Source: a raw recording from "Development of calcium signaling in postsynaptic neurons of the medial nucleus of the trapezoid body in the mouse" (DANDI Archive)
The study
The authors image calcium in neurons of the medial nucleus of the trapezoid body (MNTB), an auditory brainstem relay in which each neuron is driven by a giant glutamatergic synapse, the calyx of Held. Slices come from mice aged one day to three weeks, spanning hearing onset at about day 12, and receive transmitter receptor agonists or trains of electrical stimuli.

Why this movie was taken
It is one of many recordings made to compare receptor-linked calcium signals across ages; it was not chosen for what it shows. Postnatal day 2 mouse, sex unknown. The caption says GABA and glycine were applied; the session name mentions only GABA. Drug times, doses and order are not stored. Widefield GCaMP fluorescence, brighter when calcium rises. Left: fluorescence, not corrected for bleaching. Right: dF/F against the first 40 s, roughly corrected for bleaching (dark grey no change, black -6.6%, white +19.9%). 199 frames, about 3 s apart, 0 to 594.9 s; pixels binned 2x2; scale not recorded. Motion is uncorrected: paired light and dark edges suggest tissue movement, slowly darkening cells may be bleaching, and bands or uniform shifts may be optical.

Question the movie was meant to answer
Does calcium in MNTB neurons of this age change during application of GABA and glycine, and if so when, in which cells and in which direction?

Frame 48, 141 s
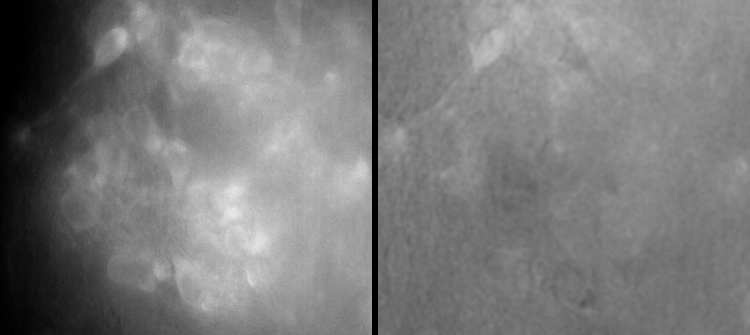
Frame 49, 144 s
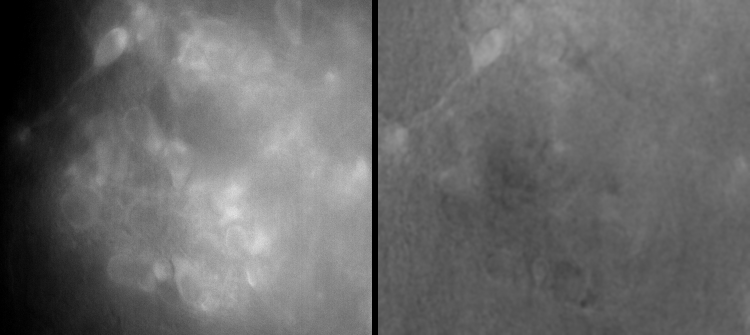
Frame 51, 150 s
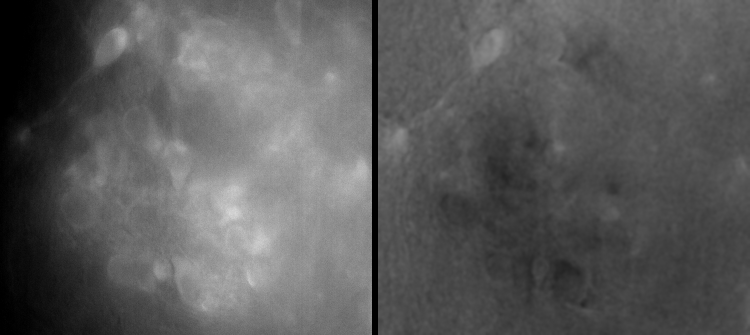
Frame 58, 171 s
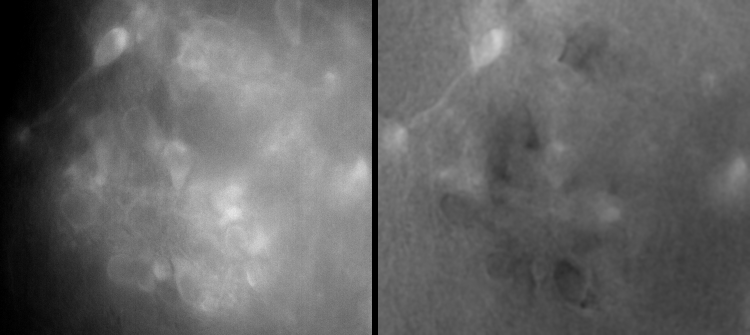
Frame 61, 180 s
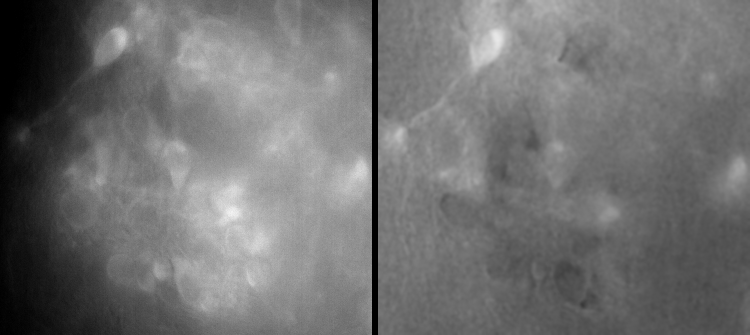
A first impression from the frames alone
Reversible fall in GCaMP signal confined more to some cell bodies than to their neighbours. Seen: signal falls across the slice from about 8% to about 1% in 15 s (138 to 153 s). Particular somata lose more, some going 1 or 2% below their start, and they regain most of it by 210 s. The dark areas match cell bodies. Inference: resting calcium fell in those cells, as chloride conductance that shunts or hyperpolarises them could cause. Loss of a depolarising drug effect, or sensor dimming by acidification, would look similar. Known: GABA is often depolarising in immature neurons, so a fall at day 2 would be notable. Drug times are missing, so the cause is open.

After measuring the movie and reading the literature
Some newborn auditory neurons dim, then recover
In one brainstem slice from a two-day-old mouse, recorded to test GABA and glycine, five of six hand-chosen cell areas abruptly lost 29-43% of their local calcium-sensor contrast and partly or largely regained it, while two of five other chosen cells gained contrast at the same time; what caused this was not tested.

What caused the fall could not be tested: drug times are not stored, no antagonist, pH or focus control exists, and none of five other movies repeats it.

Neonatal neurons usually hold much chloride, so GABA and glycine are expected to depolarise them and raise calcium. The source paper reports that in the MNTB: an increase at birth, smaller at P2-P3, gone by P7. In this P2 slice fluorescence climbs for 138 s, drops across the field from 8.8% to 0.8% in 15 s, and climbs again to about 12%. The field-wide drop is ambiguous: scattered light from dimming cells, lamp, or solution level.

On top of it some somata lose more. Six of seven circles exceed their surroundings; one does not. Local contrast, which is less affected by diffuse light, falls to 0.57-0.71 in five of six chosen areas, from a first step at 141 s, and to 0.89 in the sixth. Five fall below their own start. Recovery by 210 s ranges from 0.73 to 1.04. A plain contrast measure gives smaller falls, 0.67-0.80. In unselected patches, 54 of 164 lose over 15%, and at eight other sampled times none do.

Other cells behave differently, but less clearly than I first wrote. Five chosen cells gain 17-46% contrast by 195 s; only two do so during the dip, and all five fall in mean intensity then. Unselected patches show no excess of risers. Because widefield light overlays cells, a dimming neighbour can alter these values. Opposite responses are therefore a lead, not a result.

Focus is the main artefact to exclude. In the five strongly dipped areas fine and coarse detail shrink together with the shape kept, whereas simulated blur removes fine detail first, and tile shifts are under 0.25 px. Yet a slow drift starts near 138 s, and a cell moving out of the plane was not simulated. I put a mainly cellular origin at about 80%.

The likeliest cause is arrival of GABA and glycine, shunting or hyperpolarising cells with tonic calcium entry (about 45%). Shunting needs no low chloride, so this is not evidence of an early chloride switch. Acidification, a spontaneous change, or the end of an earlier response remain possible.

The nearest report is the source paper itself, with increases only at this age and cited decreases in the lateral superior olive in week two. Ten searches found no calcium fall in P2 MNTB. The deciding test is timed, separate GABA and glycine, with gabazine and strychnine, and tdTomato, already in these mice, as a focus reference.

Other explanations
1) Real focus change (about 0.15 as main cause). Against it: tile shifts by 150-159 s are under 0.25 px; simulated blur removes fine detail first (0.59 fine, 0.99 coarse at 2 px), and late frames show this in part; dipped cells do not. For it: sideways drift starts near 138 s, growing to about 1 px by 270 s, and relative sharpness dips then rises; blur was simulated in 2D, so a cell leaving the plane was not tested; a blur/shift/brightness model explains 37% of the dip map. 2) Lamp or solution level: may cause part of the field-wide 6-7%; does not give cell shapes, nor contrast gain in two cells. 3) Acidification through bicarbonate-permeable GABA-A channels (about 0.15): not excluded. 4) Swelling diluting the sensor (about 0.05): not tested. 5) Spontaneous change, or the end of an earlier depolarising response (about 0.2): drug times are missing, and the rise before 138 s could be an early response.

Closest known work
Nearest: PMC13679670 (opened): same tissue, age and drugs; reports only increases at P1-P3, and cites falls in calcium in LSO in week two (those primary papers not opened). Left as new: a fall in sensor signal in part of the cells at P2 in an MNTB recording, in one slice, cause unknown. PMC3587803 (passages opened): neonatal hippocampus; GABA agonist excites, with a late inhibitory phase, and the authors allow that a population may mix excited and inhibited cells; spiking, not calcium. PMC3777950 (passages opened): GABA/glycine depolarising at immature MNTB-LSO synapses. PMC4060731 (passages opened): strong KCC2 in superior paraolivary neurons. PMC12292292, PMC3807543 (abstracts only): bicarbonate current, background to the pH rival.

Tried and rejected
Brightness alone: dip 4.5-7.0% across brightness bins, does not give the cell pattern. Blur/shift/brightness regression: R2 0.37, cell pattern remains. Simulated blur and late frames as controls for loss of focus. Dropped after recheck: the claim that neighbours in general brighten in step with the dip, because unselected patches show no excess of risers and 3 of 5 chosen cells rise only later. Projection and processing: widefield images overlay cells at several depths, so a dimming neighbour can raise or lower a cell's measured contrast; circles and contrast areas were chosen from the dip map, hence the unselected patches. All 199 frames were used, without time averaging or the dF/F panel's bleach correction; 8-bit display was inverted and checked against dF/F (r 0.997); saturation 0.01%. Bands in rec_16244217 rejected as a replicate.

